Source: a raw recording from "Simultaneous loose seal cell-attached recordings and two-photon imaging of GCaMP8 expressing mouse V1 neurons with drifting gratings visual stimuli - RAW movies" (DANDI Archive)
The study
The authors test jGCaMP8 calcium sensors in layer 2/3 of mouse primary visual cortex. Sensors are delivered by AAV (synapsin promoter). Lightly anaesthetised mice view full-field drifting gratings with the opposite eye while cell bodies and neuropil are imaged by two-photon microscopy and a loose-seal pipette records one neuron's action potentials.

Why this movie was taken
It is one of many paired imaging and spike recordings, not chosen for what it shows. The sensor is jGCaMP8f, brighter as calcium rises; depth about 130 µm. The pipette-recorded cell, a putative interneuron, lies about 42% from the left and 62% from the top of each panel. Top: fluorescence, fixed contrast. Bottom: dF/F of the same field against each pixel's 25th percentile in the clip, black -15.1% to white +69.6%, so baseline comes from the clip itself. Pixels 0.42 µm. Acquired at 122 Hz, 20 raw frames averaged per frame (about 0.16 s each), so single spikes may blur together; 201 frames, 0-32.8 s. Lightly smoothed; no motion or bleaching correction. Gratings (0.05 cycles/degree, 1 Hz): 180° at 1.8-3.8 and 5.8-7.8 s; 90° at 9.8-11.8; 360° at 13.8-15.8 and 17.8-19.8; 135° at 21.8-23.8 and 25.8-27.8; 45° at 29.8-31.8. The picture may be rotated or mirrored.

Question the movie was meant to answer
How quickly and reliably does the sensor's fluorescence report the recorded neuron's action potentials during visual stimulation?

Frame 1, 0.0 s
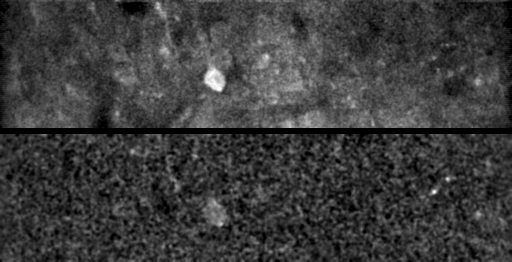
The recorded neuron, a putative interneuron in layer 2/3 of visual cortex, sits among dimmer cell bodies and a felt of axons and dendrites that also carry jGCaMP8f. Each action potential opens voltage-gated calcium channels; calcium binds the sensor's calmodulin domain and brightens it, then buffers and pumps bring calcium back down. Interneurons often fire fast and buffer calcium strongly, so their fluorescence tends to follow firing rate, and 0.16 s averages will blur spikes within a burst. Gratings will change the excitation reaching this cell through the visual pathway and local pyramidal cells, while the pipette gives the true spike times.

No grating is on yet, but the neuron is already above its own clip baseline: its whole soma stands out modestly in dF/F, so it has probably been firing spontaneously. Its strong raw brightness is weaker evidence, because heavy sensor expression would look the same. Two small spots far from the soma are also raised, probably boutons or dendritic segments of other cells, and a thin neurite near the recorded cell is faintly raised. Most surrounding neuropil shows no coordinated rise, so the local network looks largely quiet. The dark gaps are probably blood vessels, which lack sensor.

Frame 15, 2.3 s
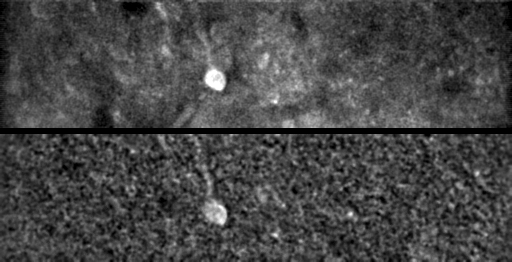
The recorded neuron fires briskly both before and after the 180° grating comes on at 1.8 s. The pipette counts 36 spikes in the first second and 24 in the next, and soma calcium follows: it peaks near 1.0 s, sags as the rate falls, is still clearly raised at 2.0 s, then climbs by 2.3 s to about the height of that earlier, spontaneous peak. The climb could be visual drive added to tonic firing, but one trial cannot separate it from another spontaneous upswing. A process leaving the soma brightens with it, consistent with spikes spreading back into a dendrite and opening calcium channels there, though synaptic calcium or a small focus shift could contribute.

A small neighbouring cell lit up by 1.1 s, stayed high to 2.0 s and had lost about half of its rise by 2.3 s. It started before the grating, so its activity was initially spontaneous; its fall fits a fast sensor once firing stops. The two cells' opposite changes argue against a uniform brightness change.

Far from both, a cluster of small neurites starts to rise at 2.1–2.3 s, a few tenths of a second after onset, as visually driven axons or dendrites would.

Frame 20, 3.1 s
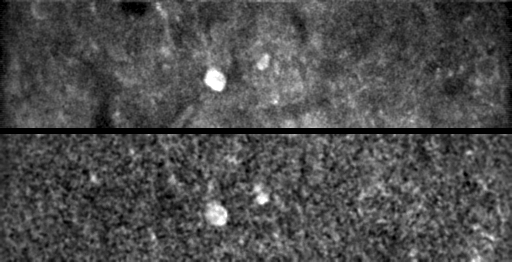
The recorded neuron keeps firing hard through this stretch of the 180° grating: the pipette counts 41 spikes between 2 and 3 s, and the soma holds a high plateau from 2.3 to 3.1 s. At such rates calcium entry from successive spikes overlaps, so the sensor reports the rate rather than single spikes.

A cluster of fine neurites and compact spots far from the soma keeps rising, from about 12% above baseline at 2.3 s to almost 30% at 3.1 s, while the neuropil as a whole gains several percent. Its start just after onset and its build-up during the stimulus make it a good candidate for visually driven axons or dendrites.

The small neighbouring cell becomes active again, lowest near 2.5 s and strongest at 3.1 s. Its earlier activity began before the grating, so this may be visual drive or another spontaneous bout. A separate compact spot, probably a bouton or piece of dendrite, peaks around 2.6–2.8 s and is falling by 3.0 s while both cells are high, so it probably follows a separate input.

The process leaving the soma faded by 2.5 s, along with a separate neurite, while the soma stayed high; that weakens my backpropagation reading and makes a small focus shift more likely.

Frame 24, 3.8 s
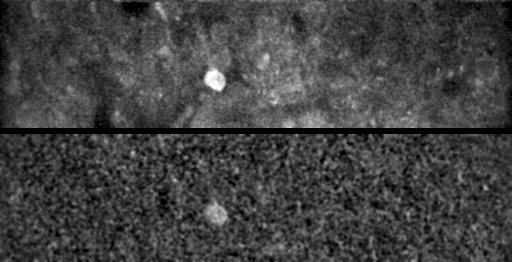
The recorded neuron slows down: the pipette counts 18 spikes between 3 and 4 s against 41 in the second before, and soma calcium holds its plateau to about 3.4 s, then steps down to a more modest elevation by 3.8 s. The fall starts while the 180° grating is still on, so stimulus offset cannot have triggered it; adapting excitation, growing inhibition or the end of a spontaneous upswing would fit. The slope need not show the exact course of the spikes, because jGCaMP8f itself decays more slowly after a train: in boutons in brain slices its half-decay lengthens from about 40 ms after one spike to about 120 ms after ten [PMC12045362]. The plateau had lasted about one full 1 Hz grating cycle without a clear dip, which gives no sign of strong phase-locking.

The small neighbouring cell declines from 3.4 s and is close to baseline by 3.8 s. The compact spot that flashed at 2.6–2.8 s flashes again at 3.4 s and fades by 3.8 s, so it fires twice within the grating, perhaps with the passing bars. The distant neurite cluster also loses more than half of its rise by 3.8 s.

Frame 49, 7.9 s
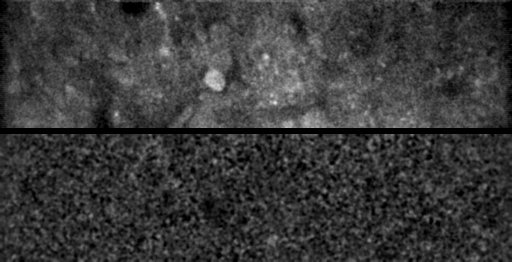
The recorded neuron drops to a slower tonic rate and shows no clear response to the second 180° grating (5.8–7.8 s). The pipette counts 15, 13 and 16 spikes in the seconds from 4 to 7 s and only 7 in the last one. Soma calcium drifts down through the gray interval, hovers a few percent above baseline to 6.7 s and slips below it by 7.9 s. It is therefore not silent: steady firing near 15 per second is almost invisible against a baseline that itself contains spiking. The failure to repeat weakens my reading that the first burst was grating-driven.

The small neighbouring cell, with an attached process, is strongly active from 4.8 s, still bright at 5.9 s and close to baseline by 6.6 s. Several distant spots, probably boutons, follow the same course, so they may share an axon or a common input. This activity began before the grating, so it was spontaneous.

The distant neurite cluster that rose with the first 180° grating rises again, starting at 5.9 s, staying more than 20% up through most of the stimulus and largely gone by 7.9 s. Onset and offset match the grating on both presentations, which supports visually driven axons or dendrites.

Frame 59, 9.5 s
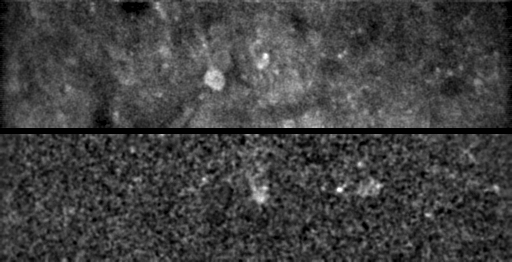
The recorded neuron is firing faster than its soma suggests. The pipette counts 24 spikes between 8 and 9 s, up from 7 in the last second, which was mostly grating, yet soma calcium only lifts from slightly below baseline to about 7% above it near 8.4 s and sags back by 9.0–9.5 s. The higher rate could be release from inhibition after the grating or chance; either way, this cell's fluorescence barely marks a change of that size.

The clearest calcium signals lie in its neighbours. A compact spot flares at 8.4 s within the small neighbouring cell, whose body rises by 8.7 s, is strongest near 8.9 s and stays high, with its process, to 9.5 s. With no grating on, this is probably a spontaneous spike bout.

Distant spots appear from about 9.0 s, several of them the same ones that lit up with this cell at 5.1 s. Repeating together strengthens the idea that they are boutons of its axon, or share its input. The position of the tissue changes by only about 0.2 µm here, so movement is a weak explanation. A soma-sized patch joins at 9.5 s. The neurite cluster that followed both 180° gratings is silent in this gray interval.

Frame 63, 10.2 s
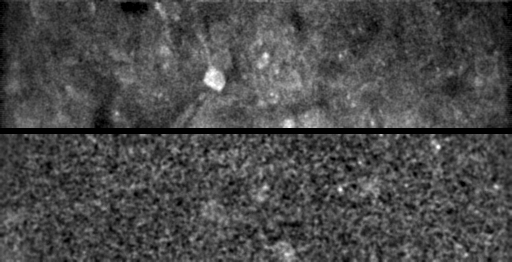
The recorded neuron, which has kept firing (22 spikes between 9 and 10 s), brightens as the 90° grating comes on at 9.8 s. Its soma goes from baseline at 9.5 s to about 6% above it at 9.8 s and about 20% by 10.2 s. The rise begins around onset and could be added visual drive, but the tissue starts to shift at the same moment and its outline and upper process sharpen, so part of the rise may be movement.

The small neighbouring cell does the reverse. Its soma stays active from 9.5 to 9.8 s, then weakens by 10.0 s. Its bout began in the gray period, so it was probably spontaneous; the drop suggests firing is stopping, perhaps through inhibition recruited by the grating or by coincidence.

A cell at the edge of the field, below the recorded neuron, brightens sharply between 9.8 and 10.2 s, just after onset, and could be visually driven, though movement could bring more of it into view. The distant neurite cluster that followed both 180° gratings also begins to rise, to about 10%.

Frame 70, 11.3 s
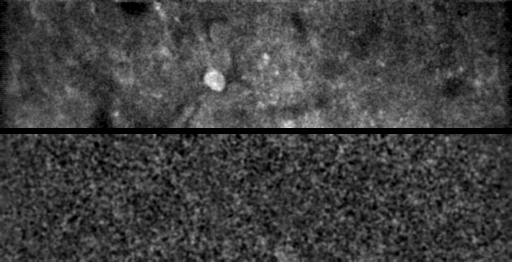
The recorded neuron fires 27 spikes between 10 and 11 s, most of the first part of the 90° grating, without producing a large calcium peak. Its soma is about 20% above baseline at 10.2–10.3 s, 13% at 11.0 s and 7% by 11.3 s, while the stimulus is still on. The tissue is displaced by about 0.5 µm near 10.7 s, which explains the brighter rim and the dark patch beyond the opposite side, so small changes within the soma should not be read as calcium.

The small neighbouring cell is almost at baseline by about 10.5 s, consistent with its bout having ended.

The cell at the edge below flashes twice, at 10.2 s and again at 11.0–11.2 s, and is close to its resting level in between. Displacement is greatest during that trough, so movement does not explain the flashes well. Their spacing is close to one cycle of the 1 Hz grating, as expected of a cell driven each time a bar crosses its receptive field, though two flashes cannot establish phase-locking. The distant neurite cluster stays modestly raised, at about 12%, to 11.0 s and is back to baseline by 11.3 s, a weaker response than to the 180° gratings.

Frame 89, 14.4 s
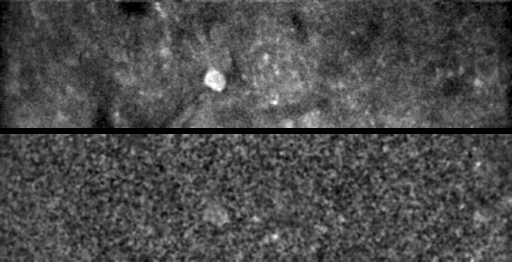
The recorded neuron has its most intense second so far, and it comes with the screen gray. The pipette counts 7 spikes between 11 and 12 s, then 47 between 12 and 13 s and 26 in the following second. Soma calcium is at baseline at 12.0 s, about 26% up by 12.5 s and 34% by 13.1–13.3 s, a smaller peak than the 41-spike second at 2–3 s gave, so fluorescence does not scale simply with spike count. The burst falls just after the 90° grating ended at 11.8 s. It could be a rebound from suppression, since the rate also rose after the second 180° grating ended, or a spontaneous burst.

The 360° grating starts at 13.8 s without reviving the cell: its soma has eased to roughly 20–27% and holds there to 14.4 s as firing slows.

The distant neurite cluster responds again, from baseline at 13.8–13.9 s to about 13% at 14.1 s and 19% at 14.4 s. Another distant spot is active from 13.4 s, before onset, and gone by 14.4 s; one near the recorded cell flares only at 13.9 s.

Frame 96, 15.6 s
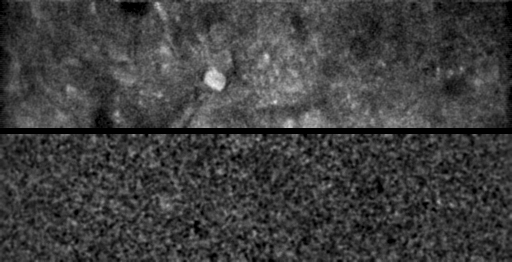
The recorded neuron slows while the 360° grating is still on. The pipette counts 18 spikes between 14 and 15 s, and soma calcium falls steadily from 25% above baseline at 14.4 s to 13% at 15.1 s and 6% at 15.6 s, without a new burst. As after the first burst, the gradual decline fits a tapering rate plus slow decay of a sensor loaded by many spikes.

The distant neurite cluster does follow the stimulus: it peaks at about 31% at 14.9 s, is still raised at 15.4 s and has returned to baseline by 15.6 s, just before offset. The compact spot that flashed twice during the first 180° grating is bright at 14.4–14.6 s, drops by more than half by 14.8 s and is near baseline by 14.9 s, a fall quick enough for jGCaMP8f in a small compartment.

Other structures are briefer and not clearly timed to the grating. Separate spots flash at 15.3 and 15.4 s, and a soma-sized patch at the field edge above the neuron flares at 15.4 s. On the opposite side of the recorded soma from the first small neighbouring cell, a second small cell begins to brighten, reaching about 20% by 15.3–15.6 s.

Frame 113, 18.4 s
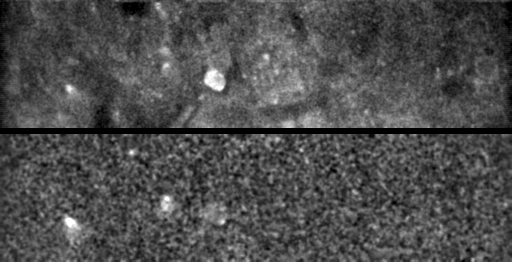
The recorded neuron steps up its firing before the second 360° grating begins. The pipette counts 17 spikes between 16 and 17 s and 30 between 17 and 18 s. Soma calcium is at baseline to 16.9 s, rises from 17.2 s to about 24% at 17.5 s, dips to 11% at 17.9 s and is back near 28% by 18.4 s. The grating starts at 17.8 s, so the first rise is spontaneous; the second could include visual drive. The tissue hardly moves.

The second small neighbour, on the opposite side of the recorded soma from the one active earlier, climbs from about 20% at 15.6 s to 34% at 16.6 s, jumps to about 50% at 16.7 s and stays there. All of this build-up falls in the gray interval, so it is not grating-driven; sustained spontaneous firing is likely, although so slow a climb could also reflect failing calcium control.

A distant cell fires too: its soma is lit at 16.4–16.6 s, with a darker, sensor-poor nucleus, and has mostly faded by 17.1 s, a brief burst with fast clearance.

After onset an intense distant spot with a short tail lights up at 18.4 s, and the grating-following neurite cluster starts to rise again. Both are candidates for visually evoked input.

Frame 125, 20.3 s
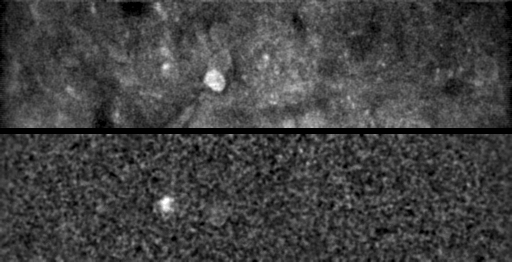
The recorded neuron fires steadily and fast through the second 360° grating: the pipette counts 30 spikes in each second from 17 to 20 s. Soma calcium only wavers around 18–30% above baseline, then falls to 14% by 20.3 s, half a second after offset. The unchanged rate across onset argues against a strong response, while the later fall could be lost drive or a spontaneous slowing.

The second small neighbour stays strongly active throughout, still near its plateau at 20.3 s. Because jGCaMP8f falls quickly once calcium is cleared, a signal that spans onset and offset suggests sustained calcium entry independent of the grating.

The intense distant neurite or bouton with a tail is a strong candidate for visual input: it peaks at 18.4 s, is nearly dark at 19.0–19.2 s, peaks again at 19.4–19.5 s and is almost gone by 20.0 s. Its one-second spacing matches the 1 Hz grating, as phase-sensitive input would; the tissue is almost still, so rhythmic movement is unlikely, though two flashes could be coincidence. The compact spot near the recorded cell also flashes at 18.5 s and again from 19.4 s. The distant neurite cluster reaches over 20% during the grating and is back to baseline by 20.3 s.

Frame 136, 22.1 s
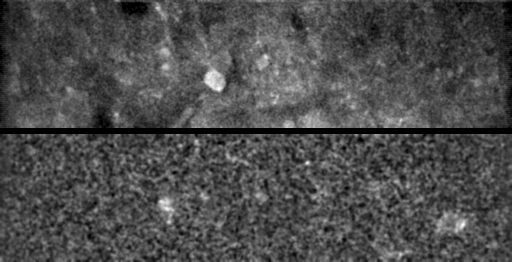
The recorded neuron settles to a moderate tonic rate, 17 spikes between 20 and 21 s and 18 in the next second, and its soma declines to about 5% above baseline by 21.8 s. It has slowed, not stopped. The 135° grating (from 21.8 s) brings a small rise to 14% by 22.1 s, but the surrounding neuropil rises by about 6% at the same time, so stray light from neurites could account for part of it.

The first small neighbour, active early in the movie, flares at 20.5–20.7 s and has dropped by about two thirds by 21.0 s, probably a brief spontaneous burst. It is modestly raised again from 21.6 s, before the grating, along with several of the distant spots that lit up with it earlier, which again fits boutons of its own axon. The second small neighbour, on the other side, stays at its plateau.

By 22.1 s the neuropil is faintly and widely raised and the grating-following neurite cluster has begun to rise, as visually driven axons and dendrites would. A distant soma-sized patch also lights up. It fills one of the dark gaps I called vessels, so this gap could instead be a cell dim at rest.

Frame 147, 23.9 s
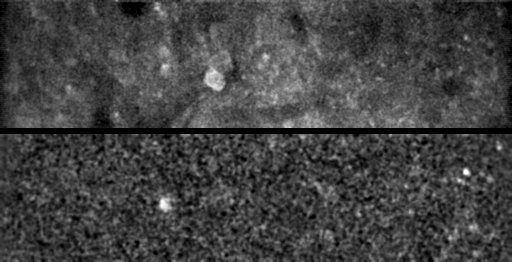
The recorded neuron keeps firing at a moderate rate through the 135° grating (21.8–23.8 s), 23 spikes between 22 and 23 s and 18 in the next second. Its soma reaches only about 18% at 22.5 s and sinks to 2% by 23.9 s, so this presentation evokes no strong response.

Distant neurites are the main responders. The cluster that followed the earlier gratings climbs from about 12% at 22.1 s to 28% by 22.6 s, peaks near 39% at 23.3 s and falls to 18% by 23.9 s, just after offset. More spots join than with any earlier grating, so 135° may suit these axons or dendrites best, though one presentation of it cannot show tuning. Their calcium rises again with each stimulus and falls after it, which makes focus change an unlikely cause. A close pair is bright at 22.8–23.0 s, weak at 23.3 s and bright again at 23.6 s, too irregular to establish 1 Hz locking.

The soma-sized patch fades over the next half second or so, fitting a brief burst.

The second small neighbour remains bright to 23.9 s, consistent with sustained calcium entry across stimuli.

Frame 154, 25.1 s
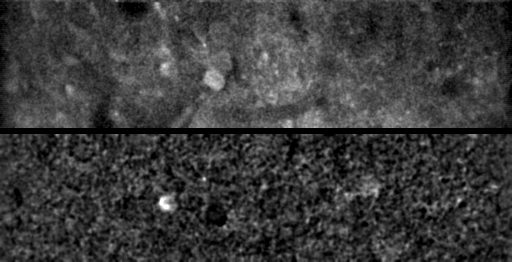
The recorded neuron slows further in the gray interval after the 135° grating: the pipette counts 11 spikes between 24 and 25 s, and the soma slides from baseline at 24.1 s to about 11% below it at 25.1 s. Lower tonic firing removes calcium that the clip's own baseline includes, so a negative signal here is expected and does not mean silence. Movement adds to it: the tissue is displaced by about 0.4 µm by 25.1 s, the dip starts on one side of the soma, and a bright neurite elsewhere dims as its focus changes. The depth of the dip is therefore not clean evidence of inhibition.

The second small neighbour remains bright, still consistent with sustained activity, though its notched outline at 25.1 s also fits displacement.

The distant neurite cluster fades from 18% at 23.9 s to 7% at 24.4 s and baseline by 25.1 s, as expected once grating-driven input ends. A patch at the field edge flares at 24.1–24.9 s, then fades, while a diffuse, soma-sized patch with short neurites emerges elsewhere from 24.8 s. With no grating on, these are probably spontaneous activity, or structures moving into focus.

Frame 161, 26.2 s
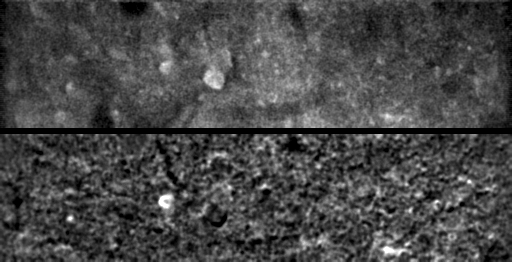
The recorded neuron keeps up a slow tonic rate, 16 spikes between 25 and 26 s, and shows no burst in the first 0.4 s of the second 135° grating (from 25.8 s). Its soma lies 10–13% below baseline to 25.6 s, then returns to baseline by 26.2 s apart from a dark lower rim. This recovery cannot be focus returning, because the displacement is still growing and reaches about 0.7 µm at 26.2 s; resumed firing, rising neuropil around the cell, or the movement itself could each contribute.

The second small neighbour stays bright across onset, with no sign of a stimulus effect. The diffuse soma-sized patch is clearest at 25.3–25.9 s and has nearly faded by 26.2 s; it began in the gray interval, so its activity was probably spontaneous.

After onset the distant neurite cluster jumps from 3% at 26.1 s to 23% at 26.2 s, with patches of neuropil and a group at the lower field edge. The same neurites have risen with every earlier grating, including those shown while the tissue was still, so visual drive is more likely than movement even though movement is strong here.

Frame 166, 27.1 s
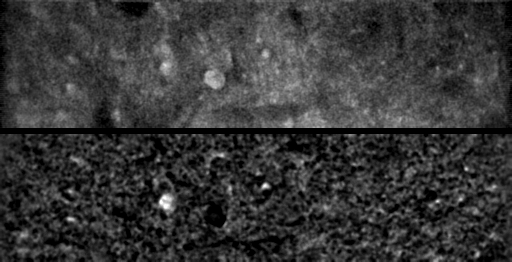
The recorded neuron shows no burst during the second 135° grating; the pipette counts only 12 spikes between 26 and 27 s, and its soma falls from baseline at 26.2 s to about 18% below it at 27.1 s. The slowing could reflect grating-recruited inhibition or fading excitation. The tissue is still displaced and other cell bodies nearby are about 7% dimmer, so movement accounts for part of the fall but not all of it.

The distant neurites give the visual response: the cluster reaches 32% at 26.4 s and stays near 26–30% to 26.7 s, then drops to 6% by 27.1 s, before the grating ends. This repeats the first 135° response but is cut short, and the whole field dims at the same moment, so a change in depth may hide the rest.

The second small neighbour stays bright, consistent with continued activity. At the position of the first small neighbour a bright edge with a dark border appears; the cell's mean signal does not rise, so this is displacement rather than activity.

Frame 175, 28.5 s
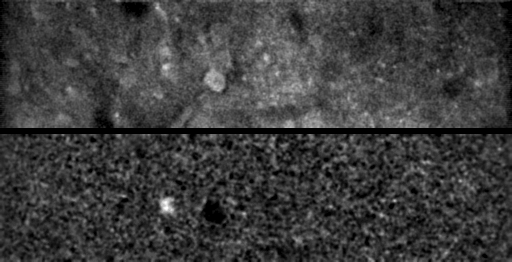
The recorded neuron stops firing: the pipette counts no spikes at all between 27 and 28 s, the only silent second so far, spanning most of the last part of the 135° grating (ends 27.8 s). Soma calcium sits at its lowest level, about 20% below the clip's baseline, from 27.6 to 28.2 s. The displacement has gone by 27.9 s while the deficit remains, and other nearby cell bodies are only a few percent low, so most of it is real loss of calcium. Tonic firing had therefore been holding this cell's fluorescence up, and the clip's baseline already contains that firing. A pause this complete could come from strong inhibition or withdrawn excitation; fluorescence still lies about 16% below baseline at 28.5 s, so there is no sharp rebound at offset.

The second small neighbour stays bright but weakens gradually, from about 62% at 27.1 s to 50% at 28.5 s, perhaps from slower firing or changed focus.

The bright edge at the first small neighbour fades as the tissue returns, which confirms movement. Isolated spots flash at 27.6–27.7 and 28.0 s, probably brief neurite activity, but most distant neuropil is quiet.

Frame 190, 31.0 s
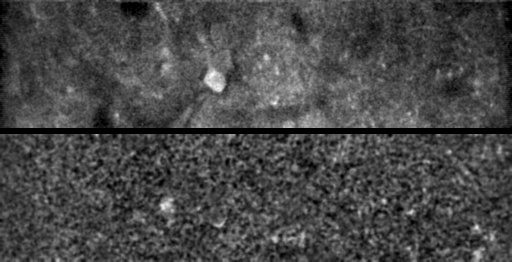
The recorded neuron comes out of its pause. The pipette counts 9 spikes between 28 and 29 s, then 28 and 29 in the next two seconds, but its soma follows late: about 16% below baseline at 28.5–29.0 s, still 15% below at 29.5 s, 6% below at 29.8 s and at baseline by 30.0–30.2 s. Firing and calcium both pick up before the 45° grating (29.8 s), so the stimulus cannot have started the recovery. The recovery also rules out bleaching as the main cause of the dip. Firing at almost 30 per second brings the soma only to baseline at first, showing how slowly this signal rebuilds. It reaches about 11% by 31.0 s; the bright crescent along the lower rim reflects a small, steady displacement rather than local calcium entry.

The second small neighbour stays bright and weakens only slightly, to just over 40% at 31.0 s.

After onset the distant neurite cluster rises from about 6% at 30.0 s to 16% at 30.3 s and 27% at 31.0 s, when spots below the recorded neuron join. The tissue position is stable through this interval, so visually driven axons or dendrites are the likeliest source.

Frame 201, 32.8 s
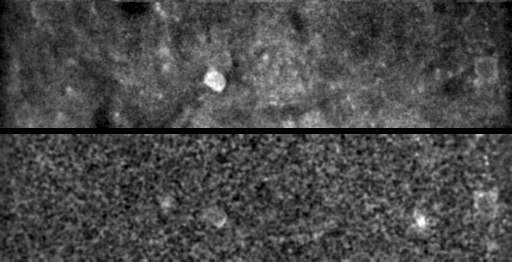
The recorded neuron ends the clip firing steadily, with no burst to the 45° grating: the pipette counts 24 spikes between 31 and 32 s and about 30 in the last second. Its soma is 15–19% above baseline to 31.8 s, dips to 7–10% at 32.0–32.1 s and is back near 20% by 32.5–32.8 s, after offset (31.8 s), so the final rise is not stimulus-driven.

Distant neurites follow the stimulus: the cluster is at its highest, about 35%, at 31.8 s, down to 20% at 32.1 s and 12% at 32.3 s. This fits input stopping and calcium clearing quickly, as after the earlier gratings.

The second small neighbour, bright since about 17 s, drops from about 45% to 30% between 31.8 and 32.0 s and holds there, as its long activity wanes.

With the screen gray, a compact spot with a diffuse halo appears at 32.1 s, peaks at 32.6 s and weakens by 32.8 s; it had flashed once before, at 4.6 s. At 32.8 s a soma with a darker, sensor-poor nucleus lights up, the same distant cell that fired at 16.6 s, again with the screen gray, so probably another spontaneous burst.

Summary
In this layer 2/3 network, action potentials open calcium channels; calcium brightens jGCaMP8f, then buffers and pumps clear it. The recorded neuron, a putative interneuron, fires tonically, 693 spikes in 32.8 s or about 21 per second, and its soma follows slow swings in that rate. Fluorescence is highest at 2.3–3.4 s (41 spikes between 2 and 3 s), rises again at 12.1–13.3 s with a 47-spike second in gray, and stays raised near 30 per second from 17 to 20 s. It is lowest at 27–28 s, when no spikes occur, and recovers before the 45° grating. No grating direction drives it consistently.

Its neighbours follow other schedules. One small neighbour fires in spontaneous bouts to about 10.5 s, with a flare at 20.5 s, and several distant bouton-like spots rise with it. A different small cell, on the other side of the recorded soma, brightens from about 15 s and stays bright, fading only late. A cluster of distant neurites rises on all eight gratings and is near baseline in most gray intervals, the clearest visual response here. Tissue movement is largest at 10–11 s and 25–27.7 s.

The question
This movie answers it partly. Spike counts per second are available, individual spike times are not, and 0.16 s averages hide onset speed. Mean soma fluorescence correlates with the counts (r about 0.63), and better when read about half a second later (about 0.75), so the rate is reported with a lag. Reliability is limited in this cell: 47 spikes in a second gave a smaller peak (34%) than 41 did (44%, if anything underestimated because the brightest frames saturate), and 22–24 spikes per second at 8–10 s left the soma near baseline. A baseline drawn from a tonically firing cell hides steady activity. The sensor also slows with use: in slice boutons its half-decay rises from about 40 to 120 ms after ten spikes [PMC12045362]. In a sparsely firing putative pyramidal cell from the same dataset, 7 spikes in 0.4 s gave a rise of about 50% that was almost gone within half a second, so slow swings here reflect mainly sustained firing.

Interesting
1. The recorded neuron stops completely for a second (27–28 s) and its fluorescence falls about 20% below the clip baseline. Confidence that firing paused is high; whether inhibition or lost excitation caused it is unknown, and displacement added to the early part of the dip. Whole-cell recording of synaptic currents would test it.

2. The second small neighbour stays bright for some 15 s across gratings and gray periods after a climb of about two seconds. It could be a tonically active neuron or a damaged cell with poor calcium control. The sustained signal is fairly certain, its cause is not. Recording from it, with repeat imaging for recovery, would separate these.

3. The distant neurites respond to every grating, by roughly 10–30%, most to the first 135° and least to 90°, while a cell at the field edge flashes about once per cycle only at 90°. Confidence is high for a visual response and low for tuning, with one or two presentations each. Many randomised, motion-corrected trials, plus tracing of the neurites, would test it.

